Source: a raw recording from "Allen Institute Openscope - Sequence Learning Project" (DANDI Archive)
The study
Head-fixed mice on a running wheel passively watch three 2 s greyscale natural clips (A, B, C) while two-photon imaging covers four visual cortical areas at two depths each. Training sessions repeat A-B-C for 50 min, then give 20 min of random order. The study asks whether cortical neurons come to predict a learned sequence, and whether this is common to several areas.

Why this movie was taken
It is one of many recordings, not chosen for its content. Awake female mouse 688425 (Cux2-CreERT2;Camk2a-tTA;Ai93, GCaMP6f in upper-layer excitatory neurons, brighter when a cell fires), V1, 275 µm deep, 55 min into a training session (two earlier ones on record), in the random block. Left: fluorescence; right: dF/F against each pixel's clip median, black 0% to white +56%; flickering speckle is noise. 142 frames over 59.32 s (about 0.42 s apart), each averaging 4 raw frames; 1.19 µm pixels; smoothed, motion-corrected by the authors. Their cell segmentation failed here. Onsets (s): B -1.2, 0.8, 18.8, 20.8, 34.8, 36.8, 54.8, 56.8; A 4.8, 6.8, 10.8-16.8 (four), 24.8, 42.8, 48.8; C 8.8, 22.8, 28.8-32.8 (three), 40.8, 50.8, 52.8; grey 2.8, 26.8, 38.8, 44.8, 46.8, 58.8. Running: 6-18 cm/s (3 s means).

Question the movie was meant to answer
Which spots brighten, when, and does their activity relate to the clips, the grey screen or running?

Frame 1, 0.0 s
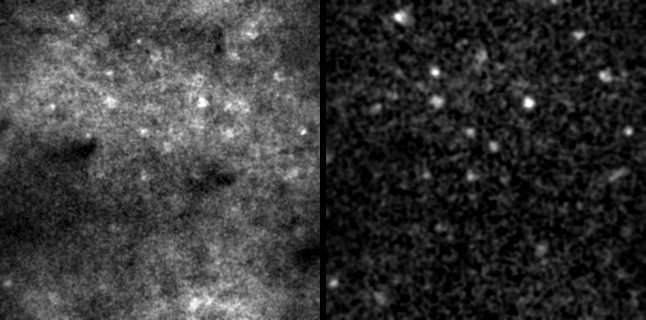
The system is a patch of primary visual cortex in an awake, running mouse, at about the depth of lower layer 2/3 near layer 4. Excitatory neurons here receive input from layer 4, from neighbours and from higher areas, while local inhibition, which is unlabelled, usually keeps their firing sparse. Spikes open voltage-gated calcium channels, and GCaMP6f brightens as it binds the calcium, then fades over several hundred milliseconds, so each spot reports recent firing. Dark tissue need not be silent: in this mouse line only about 40% of single spikes were detectable even at high zoom [PMC8060029]. The diffuse fluorescence is probably neuropil, the mesh of labelled dendrites and axons, and the dark patches are probably blood vessels or their shadows.

The experiment asks whether cells in a mouse that saw A-B-C repeatedly now respond to clip identity, to broken expectation in random order, or to running.

At this moment clip B has been on for 1.2 s, and only a dozen or so compact, roughly soma-sized spots stand clearly above their own medians. The two strongest lie near the centre of the upper half and near the upper left edge; both are bright in raw fluorescence too, so those neurons have probably just fired bursts. Most other tissue is quiet. B may be driving these cells, but running or spontaneous activity could too; the B repeat at 0.8 s offers a first test.

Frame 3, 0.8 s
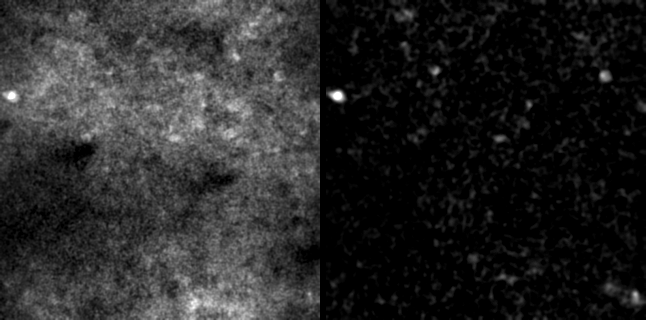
The population is handing activity from one small set of neurons to another during the last part of clip B. The central neuron still holds calcium at 0.4 s but is nearly back to baseline at 0.8 s, a decay fast enough for GCaMP6f once a burst ends. A neuron near the upper right edge peaks at 0.4 s, beside a neighbour that is bright only then, while one at the left edge lights up at 0.4 s and stays strongest. Such staggered bursts could follow different moments of the clip, although spontaneous or running-related firing would look the same in one pass.

The surrounding neuropil also dims by about 6% between 0.0 and 0.8 s, perhaps because shared input has fallen. The tissue stays still and keeps its resting texture, so a focus shift is unlikely to explain it. The second B is only starting, so these signals belong to the first; whether the same cells return in the same order is the real test.

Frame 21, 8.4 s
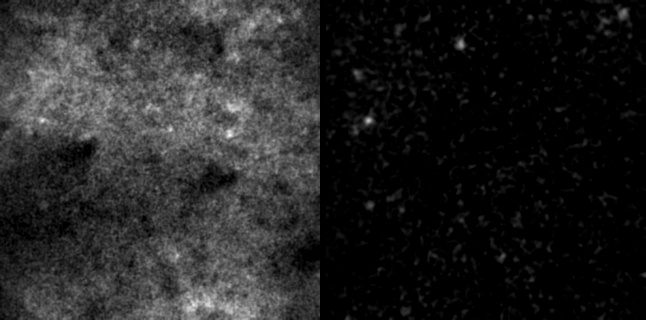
The second pass of clip B again recruits a scattered set of neurons at once, the first evidence here for a response tied to the clip. At 2.1 s, 1.3 s into B and close to the clip phase of the opening frame, about a dozen cells are bright; the strongest, right of centre in the upper half, sits exactly where the central neuron led the first time. The neuropil rises by about 4% with them and falls before B ends, so shared input is likely.

When the screen is grey the population falls nearly silent, except for one neuron near the upper left edge. It fires twice, bright at 3.4 s, near baseline around 4 s, then bright again from 4.6 to 5.0 s and gone by 5.9 s, during A. It may respond to the grey screen, or be firing spontaneously; the second burst comes too late for a simple offset response.

The diffuse signal jumps just as A replaces grey, then sinks while A continues. Clip A draws few cells: almost nothing 1.1 s into its first pass, then a few weak ones late in the second. Running averaged 12, 12 and 10 cm/s over these 9 s, so the contrast with B argues more for clip selectivity than for a change in running, though arousal may also have changed.

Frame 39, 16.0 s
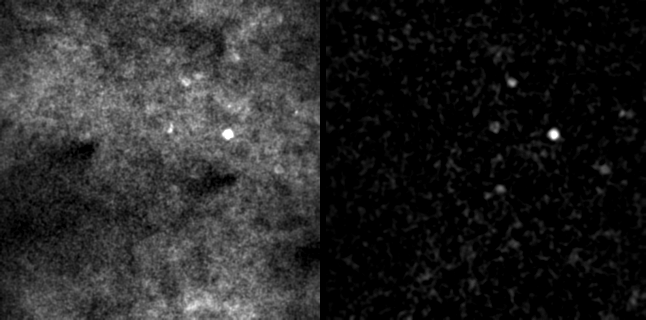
A single neuron now dominates the patch, firing once per pass while clip A runs over and over. Right of centre in the upper half, it is near baseline 1.0 s into the first of these passes (11.8 s), strong at 1.4 s, and strong again from 0.7 to 1.9 s into the next. It sags at 13.0 and 15.1 s, 0.2 to 0.3 s after each restart of A, then climbs again. GCaMP6f usually fades in under a second, so each pass needs fresh spikes, and the broad middle-to-late part of A is a plausible drive. Yet it was quiet in the late-A frame at 8.4 s, so A alone is not enough; repetition, arousal or internally sustained firing may set its gain.

A second neuron, about 10 µm away and almost touching, briefly outshines it at 12.6 s, so the two are easily confused.

Clip C had recruited a different few: one neuron toward the lower right at 0.9 s, then two strong cells on the left as C ended, too early for A to explain. The neuropil rose early in C, probably from shared input.

Around the dominant neuron, A draws changing partners. Two other strong cells appear beside it at 14.3 s but not in the next pass, so A still shows no reliable ensemble.

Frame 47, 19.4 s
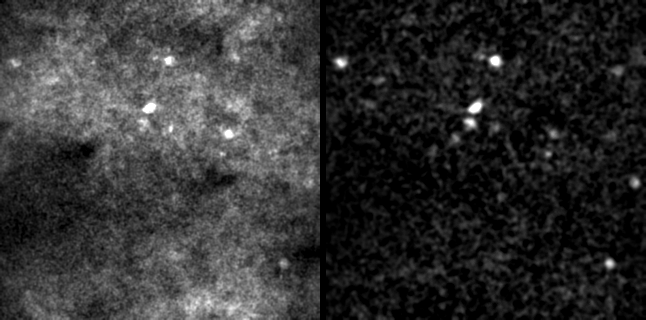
The neuron right of centre keeps firing in time with clip A. It is strong late in the third pass, near baseline 0.4 s into the fourth, strong again at 0.9 and 1.3 s, then weaker as B begins. This is its fourth pass in a row with firing in the middle and late part of A, which fits a broad clip-locked response. Its silence at 8.4 s still means repetition or brain state probably sets how strongly it fires.

By 18.5 s the almost-touching neighbour is firing too, so part of the signal at A's end is not the same cell.

Another neuron, up and left of it, peaks 0.4 s into A, fades within a second and returns 0.6 s into B. It may signal clip onset rather than identity, though two events could be chance.

Several cells join at 1.3 s into this A but were weak or absent at nearly the same phase of the previous pass, so the ensemble remains unreliable. By 0.6 s into B, activity has moved to a partly different set, including a neuron at the upper left edge.

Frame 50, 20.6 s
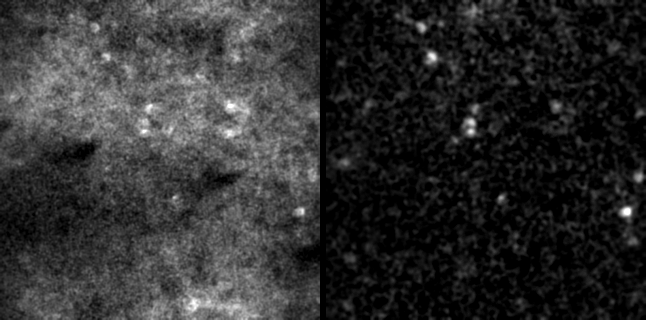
Clip B is moving through the population as a relay of brief bursts rather than one sustained ensemble. The neurons active 0.6 s into B, including those at the upper left edge and in the upper part of the patch, fade to near baseline by 20.2 s, about as fast as GCaMP6f should after firing stops. In the tight cluster near the centre of the upper half, the uppermost cell stays strong until 19.8 s and then weakens, while the lowest of the group becomes prominent at 20.2 s.

A lone cell just below mid-patch then peaks at 1.4 s and is mostly gone 0.4 s later, when a right-edge neuron and two upper-left cells brighten. Different cells may prefer different clip moments, though spontaneous firing could also look staggered.

Shared input swells across the patch at the same time: the diffuse signal peaks about 6% above its median near 1.0 to 1.4 s into B and falls before B ends, as in the previous pass. Yet only about half a dozen cells are clearly active near 1.4 s, against about a dozen near 1.3 s earlier, and the neuron that led both earlier passes is barely above baseline. B's common drive is therefore steadier than the choice of cells, perhaps because brain state or inhibition sets each cell's gain. The repeat starting at 20.8 s will test this order.

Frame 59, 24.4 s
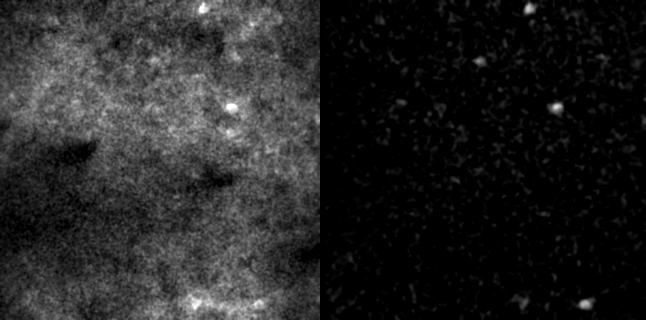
Clip B's repeat brings back its earlier leader for a moment, then a different neuron takes over and fires across the change to C. The cell that led 1.2 to 1.6 s into the first B passes is bright again at 22.3 s, 1.5 s into B, making it the best clip-timed neuron so far. By 22.7 s another neuron, about 32 µm above the one that followed clip A, is the strongest cell; it stays strong to 0.8 s into C and fades by about 24.4 s. That outlasts a brief GCaMP6f transient, so it probably fired repeatedly, driven by features shared by late B and early C, by arousal or by recurrent input. The A-following neuron itself stays near baseline; its almost-touching neighbour fires at 22.3 s and again at 23.1 to 23.6 s.

Otherwise the relay is not restored. A right-edge neuron dominates from 21.0 to 22.3 s and a close pair at the lower right flashes 0.7 s into B; none was prominent at those moments of the first pass. The diffuse signal still rises mid-clip, so shared drive recurs while many of its targets change.

During C, a neuron up and left of the long-firing cell bursts at 0.8 s. Neither the lower-right neuron nor the two late left-side cells of the previous C reappear at similar phases, so C has no stable ensemble so far either.

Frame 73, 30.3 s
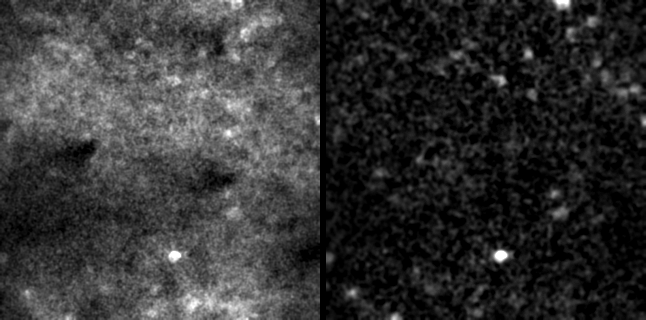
The population goes from near silence during clip A and the early grey screen to broad firing in the next clip C. At 0.4 s into A the late-C cells have mostly faded and a right-edge neuron stands out; at 1.7 s only one lower-right neuron is bright. The neuron that followed A through four passes stays near baseline, so A alone does not drive it. Grey leaves almost no cell active at 27.3 s, but a few in the upper part brighten at 28.2 s, so grey does not silence the patch completely. One upper-left cell stays bright 0.6 s into C.

By 1.5 s into C one to two dozen neurons are active, led by one in the lower centre, and the diffuse signal has risen by about 4%. Yet almost none match those 1.6 s into the previous C; the right-edge neuron, faint then and stronger now, is the main candidate for overlap, but it also fired early in A. Clip content alone therefore fits poorly. The tissue has not moved and its resting texture is unchanged, so the burst is not a motion artefact; shared input or arousal may have raised excitability.

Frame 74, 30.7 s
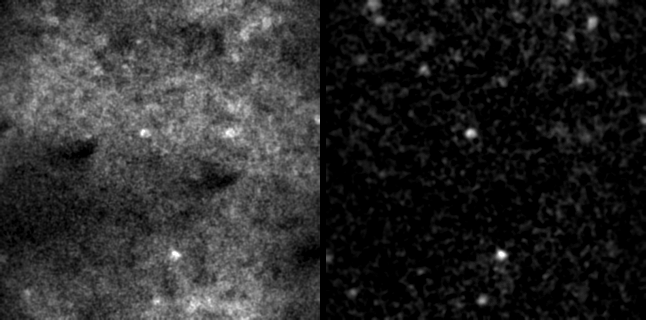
Late in clip C, 1.9 s in, the broad activity has broken up: most of the neurons firing 0.4 s ago fall silent while a smaller, different group starts. The cells in the upper centre, the top-edge cell, the pair toward the right edge and the pair below mid-patch on the right all fade toward baseline, quickly enough for GCaMP6f once spiking stops. Over the same interval a neuron left of centre goes from undetectable to one of the two strongest, and weaker cells appear at the upper left and near the bottom. The lower-centre neuron stays bright, so it probably fired again or had a larger burst to clear.

The next C has not begun, so this turnover cannot be a response to its onset. Different cells may follow different moments of the clip, or spontaneous firing may be staggered. The tissue is steady, so the gains and losses are changes in calcium. The left-of-centre neuron sits where the lowest cell of the cluster fired 1.4 s into B at 20.2 s, so if it is that cell it is not selective for C. The diffuse signal falls too, as shared input presumably drops. The C repeat should show whether this neuron returns near 32.7 s.

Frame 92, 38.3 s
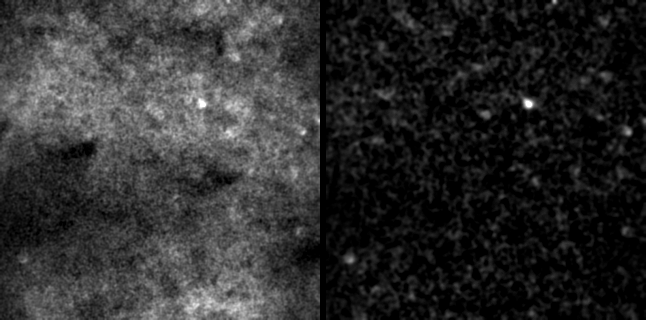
The late-B neuron returns, the main event here: at 38.3 s, 1.5 s into B, the cell that led at 0.0, 2.1 and 22.3 s is again the strongest in the patch. It was silent through three C passes and the first of these two B passes, so its clip timing is consistent but its gain is not. It sits only about 12 µm below the neuron that led 1.2 s into C at 32.0 s, so close neighbours can prefer different clips.

The C repeats recruit partly different cells each time. A right-edge neuron stays bright from 31.6 to 34.9 s, through most of the second and third C and into B, with only a dip near 33.2 s. Such persistence fits sustained firing better than tuning to one moment, and its earlier activity during A rules out exclusive C tuning. The lower-centre neuron returns in the second C but is silent 1.7 s into the third. The left-of-centre neuron does not reappear then either, although no sample falls at exactly 1.9 s.

B begins sparsely, with a lower-left neuron leading at 35.3 to 35.8 s. At 37.0 s the top-edge cell is still active, as it was in late C, while an upper-left cell and a second right-edge neuron, about 20 µm from the first, join early in the new pass. That second neuron also dominated early in the B pass at 21.0 s.

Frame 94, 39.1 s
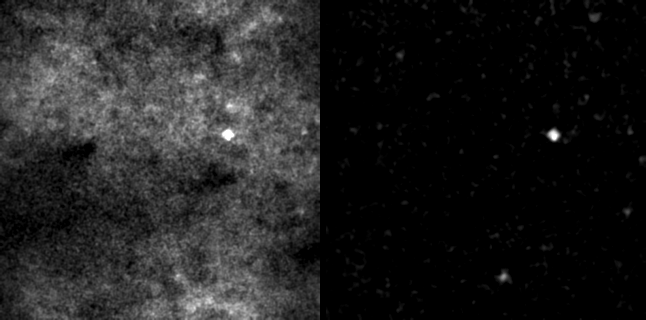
The end of clip B leaves the population almost silent except for one neuron right of centre, now the strongest cell 0.3 s into grey. It was near its median 0.1 s before grey began, so it has just started firing. It could be signalling clip offset, but no such cell stood out 0.5 s into the previous grey period. A delayed response to late B or an internally generated burst remains possible. Its position matches the neuron that followed clip A through four passes, so that cell can also fire without A.

The late-B leader of 38.3 s is gone by 38.7 s, while a separate neighbour to its right and an upper-right cell brighten briefly, then fade. That neighbour is the neuron that took over 1.9 s into B at 22.7 s, so it may favour the very end of B. One cell near the bottom also brightens as grey begins. The neuropil falls by nearly 5% within 0.4 s, consistent with lost visual drive.

A right-edge cell was weakly active 1.5 and 1.9 s into B. It is the one that fired early in this pass and in the 20.8 s pass, not the sustained right-edge neuron of the C repeats, so it is a B candidate.

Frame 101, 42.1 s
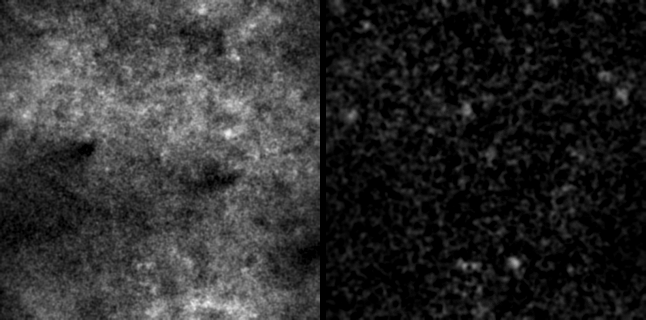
The grey screen leaves single neurons firing in turn rather than silencing the patch. The cell right of centre fades over about a second after clip offset, as expected of GCaMP6f after one burst. A neuron near the lower right edge starts at 0.7 s into grey and is the strongest cell at 1.2 and 1.6 s, then is almost gone 0.4 s into C. Its late start fits spontaneous or running-related firing better than an offset response, and grey has not repeatedly recruited the same cell.

When C begins, the diffuse signal climbs from about 4% below its median to 2% above, supporting the earlier idea that neuropil tracks visual drive; the tissue is steady, so focus is an unlikely cause. Few somata follow: the top-edge cell is bright at 0.4 s and fading by 0.9 s, when two upper-left cells and one near the bottom right appear briefly. One of these upper-left cells is the neuron that fired in the first grey period, so it is not confined to grey. By 1.3 s only weak cells remain, unlike the broad firing 1.5 s into an earlier C. At this point, shared input seems insufficient to recruit a C ensemble, perhaps because inhibition or brain state sets its gain.

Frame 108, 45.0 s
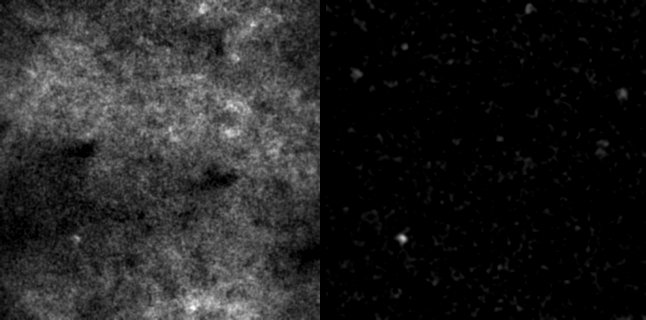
Clip C does recruit a burst here, only late: at 1.7 s, about half a dozen neurons fire, led by one at mid-patch and one at the bottom edge. One of the others, in the upper left part of the patch, also fired weakly 1.5 s into C at 30.3 s, so it is a candidate for late C. Most fade by 0.1 s into A, too soon for A's content to explain much.

Clip A then builds its own group. Three cells stand out at 1.0 s and about six at 1.4 s, in the upper centre, upper left and along the right side. One just right of centre lasts through both samples, probably firing more than once. Another A pass also peaked near 1.3 s, so a feature at that moment may drive recruitment, though its gain varies. An upper-right member also fired late in the B passes at 0.4 and 38.7 s, so it is not selective for A.

Diffuse signal is high as A begins and falls while A is still playing, as it did in most earlier A passes, and unlike B, where it usually peaks mid-clip. Neuropil therefore tracks clip content rather than simply the presence of a clip.

By 0.2 s into grey, most cells have faded as one lower-left neuron starts, perhaps an offset response or spontaneous firing.

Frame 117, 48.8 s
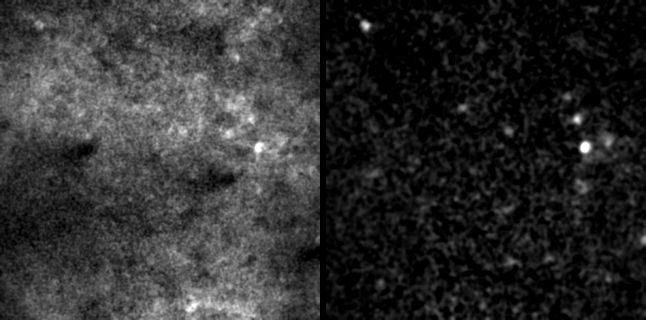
The grey screen again leaves V1 with sparse, serial firing, and one cell takes a long turn. The lower-left neuron fades by 46.3 s, while a neuron just below mid-patch, strong at 45.4 and 46.3 s, is nearly gone by 47.1 s. Small spots in a line to its lower right come and go with it, possibly including its dendrite. A neuron near the upper left corner, weak early on, dominates from 46.7 to 48.0 s and is fading at 48.8 s. This outlasts one brief GCaMP6f transient, so it probably fired repeatedly. Its position matches the neuron that fired in the first grey period, making it the best candidate for grey preference, though it was silent in the two intervening grey periods and fired once during C; running or internal drive could also explain it.

A strong neuron and several weaker neighbours on the right start at 48.4 s, while the screen is still grey, and strengthen as A begins; the diffuse signal has been rising since about 47.5 s. A's content therefore cannot have started this. Arousal, movement or anticipation of the next clip's timing is possible, though such a rise was small or absent in earlier grey periods.

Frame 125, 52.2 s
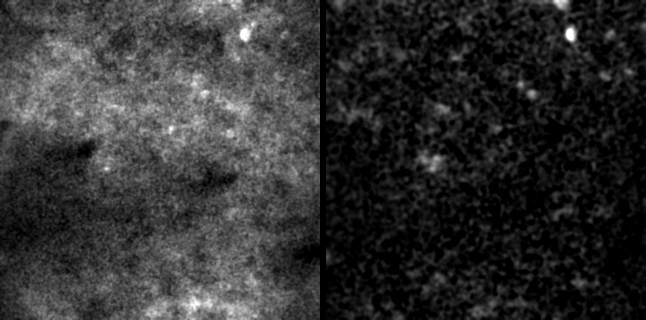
Clip A rebuilds little of its earlier group, and the patch hands activity from cell to cell instead. At 0.4 s into A, a neuron left of centre in the upper half, faint at onset, becomes one of the strongest. It also fired 0.3 s into A at 15.1 s and weakly at 13.0 s, so it is the best early-A candidate, though most A passes lacked it. A right-edge cell joins it while the earlier right-side leader fades, as expected of GCaMP6f after a burst. By 1.3 s only one upper-right neuron stands out clearly, with weaker signals to its lower right; it strengthens at 1.7 s and is gone 0.1 s into C. It belonged to the group 1.4 s into the previous A, but its partners are missing, so any feature at that moment drives individual cells rather than an ensemble.

The upper-left-corner neuron stays active 0.4 s into A, so its firing or calcium tail outlasts the grey.

C starts almost silent. One left-of-centre cell is bright at 0.5 and 0.9 s, then fades by 1.4 s as an upper-right neuron fires strongly beside a top-edge cell. This top-edge cell lies about 40 µm from the one active early in C; it fired 1.5 to 1.6 s into the C passes at 28.8 and 30.8 s, and its upper-right partner did so weakly. That pair is a recurring late-C response, while total recruitment remains below the 30.3 s burst, consistent with changing internal gain or inhibition.

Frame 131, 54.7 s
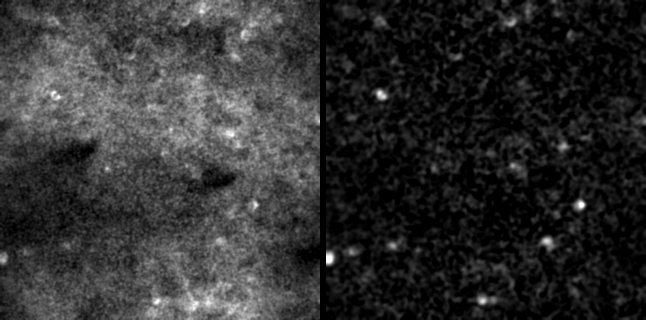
The end of clip C has recurring participants, although each pass selects only some of them. A neuron at the lower left edge brightens 1.8 s into the first C and strongly 1.9 s into the repeat, both before the next clip begins; it had risen weakly at the same stage of the 28.8 s pass. An upper-left-of-centre cell, bright 1.8 s into the first ending, also fired 1.5 s into the 28.8 s pass and 1.7 s into the 40.8 s pass, and returns weakly 1.5 s into this repeat. A mid-patch neuron, one of two that start with it, had led 1.7 s into the 40.8 s pass. This fits tuning to late C, with gain that varies from pass to pass.

Other partners change: upper-left and lower-right cells join at the second ending. The other mid-patch neuron peaks 0.2 s into the repeat and fades over more than a second, so it probably fired again, while the recurring one is dark by 0.6 s. The bottom cell persists through the repeat, suggesting sustained firing rather than tuning to one moment.

The repeat stays sparse until several cells join at 1.5 s, again favouring late recruitment. Top-edge signals arise at more than one site, so they belong to different neurons.

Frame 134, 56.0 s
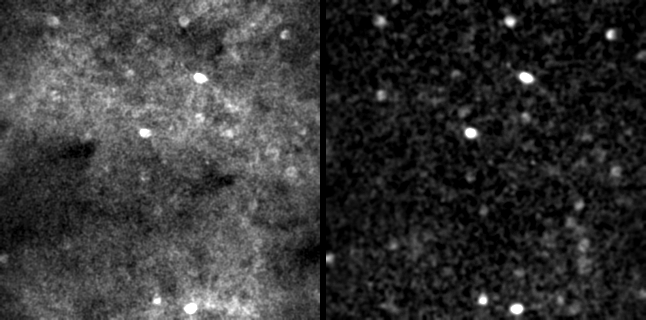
Clip B brings in a new group of neurons, adding cells in steps rather than all at once. The late-C pair on the lower right fades as B starts, and the lower-left-edge cell declines more slowly, probably clearing a larger burst. By 0.3 s into B, a top-edge cell and one left of centre are strong, and the right-edge neuron that fired early in the 20.8 and 36.8 s passes of B is active again. At 0.7 s an upper-right cell, an upper-central cell and one below mid-patch have joined, and by 1.2 s the last is nearly gone while the upper-central cell leads, with a bottom-edge neuron now strong beside the earlier bottom cell. The diffuse signal swells to about 5% above its median, as in most B passes.

That earlier bottom cell vanishes and then returns, so it fires in separate bursts. The left-of-centre cell dips and recovers, so it too probably fired again.

The upper-central leader is not the neuron that led 1.2 to 1.3 s into the first two B passes: it lies nearly 30 µm above that cell, which is still quiet. The same clip moment can thus be carried by a different neighbour, presumably because internal gain varies.

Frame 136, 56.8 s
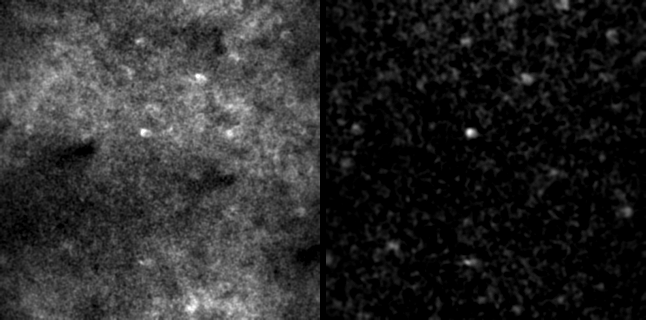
Clip B ends with the population collapsing from a broad burst to almost one cell, but its most reliable neuron keeps its appointment. At 1.6 s into B the upper-central leader is weakening while a cell nearly 30 µm below it, faint at 1.2 s, becomes prominent. Its position matches the neuron that fired 1.2 to 1.7 s into the passes starting at -1.2, 0.8, 20.8 and 36.8 s, so it probably follows a particular late moment of B. It was weak in the 18.8 s pass and silent in the 34.8 s pass, so its gain varies. The downward handover itself is less telling: the one in the 18.8 s pass involved a different cluster about 70 µm away.

The upper-right and upper-left cells fade quickly, while different cells near the top and bottom right flash at 1.6 s and are weak or gone 0.4 s later. The left-of-centre neuron outlasts them, either clearing a large burst or firing again.

Diffuse signal also drops, as it did at most earlier B endings, so shared input probably falls late in B; the tissue is steady, so focus is an unlikely cause. The repeat is only just starting.

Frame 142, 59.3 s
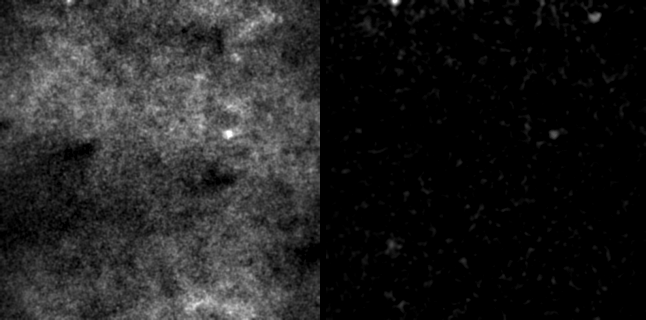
The repeat of clip B recruits the late-B neuron again but does not repeat the order of its neighbours. It is the brightest upper-central cell 1.3 s into B, with the previous pass's leader weak above it; by 1.7 s a third cell, about 25 µm below, leads and stays bright 0.1 s into grey. In the previous pass the late-B neuron was the last of the group to rise, so the timing belongs to that cell rather than to a fixed chain of neighbours.

The left-of-centre neuron fades within 0.4 s as one right of centre fires, at the position of the cell that followed clip A earlier. A broader group joins at 0.8 s, then mostly fades. The right-of-centre cell has had high resting fluorescence from the start, about a quarter above its surroundings, and stays some 40 to 55% above them from 57.2 to 59.3 s, so it probably fires repeatedly here while dF/F makes its rise look modest.

Diffuse signal swells mid-clip and falls as grey begins, fitting lost shared input. By 0.5 s into grey, the upper-central cells are quiet and separate top-edge and upper-right cells are active, as offset responses or spontaneous firing. B thus has the best timing evidence here, carried by single neurons and shared input more than by a stable ensemble.

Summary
Upper-layer excitatory neurons in V1 fire sparsely, in brief, staggered bursts that GCaMP6f reports as spots usually fading in under a second. Visual input, recurrent excitation and unlabelled inhibition presumably set who fires. About a dozen cells were active at 0.0 s, 1.2 s into B. One neuron fired in the middle to late part of each of four consecutive A passes (12.2-18.5 s), then not in the next three; a different neuron, 32 µm away, fired across B and C (22.7-24.4 s). The third B pass ran as a relay of small groups (19.4-20.6 s). C recruited broadly at 30.3 s, far less at 42.1 s. Grey left one or a few cells firing in turn (39.1-40.4, 45.4-48.4 s). Diffuse signal followed the stimulus: on average it rose about 3% by mid-B and fell before B ended, stayed about 1% below its median through most of A, rose modestly in C and sat about 3% low in grey. The tissue moved less than about 0.5 µm and kept its resting texture, so motion or focus is an unlikely cause.

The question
Largely yes for the clips. Scattered somata brighten, mostly mid-to-late in clips, with few in grey. Clip and phase explained more of their activity than any shifted assignment of clip labels (19% against at most 14%). The clearest cell fires 1.2-1.7 s into B in seven of eight passes, one of them weakly (0.0, 2.1, 20.2, 22.3, 38.3, 56.4, 58.1 s), and never comparably at that phase of A, C or grey. Candidates for late C recur in two to four of eight passes. Most cells recur irregularly, so no full ensemble is stable. One upper-left neuron fires in three of five full grey periods but also once in C, so grey preference is only possible. Running shows a weak positive relation to the number of active cells (rank correlation about 0.4 over twenty 3 s means), not clearly beyond chance. Prediction is untested, without an ordered block here.

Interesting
1. One neuron marks late B while close neighbours vary: in the last two passes the handovers involved different pairs. Confidence is moderate to high for the timing, low for any chain. Sparse sets in which a few cells are reliable and many vary are known for natural images in mouse V1 [PMC7018721]. Test with many B passes and tracked somata.

2. The neuron that followed four A repeats was silent at that phase in the other five A passes, yet fired after B (39.1 s) and in B (57.2 s). Repetition, arousal or a passing internal state may set its gain. Confidence is high for the pattern, low for the cause. Test with controlled runs of repeats, pupil tracking and interneuron silencing. Its resting fluorescence is high, so dF/F can understate it.

3. Diffuse signal is more dependable than single cells, as reported for neuropil during gratings [PMC5519560]. Its A, B and C profile recurs in two other V1 recordings of this mouse (r about 0.9) and more weakly in PM of another. Confidence is high that clips drive it, low for the source. Imaging labelled axons and dendrites separately would identify it.

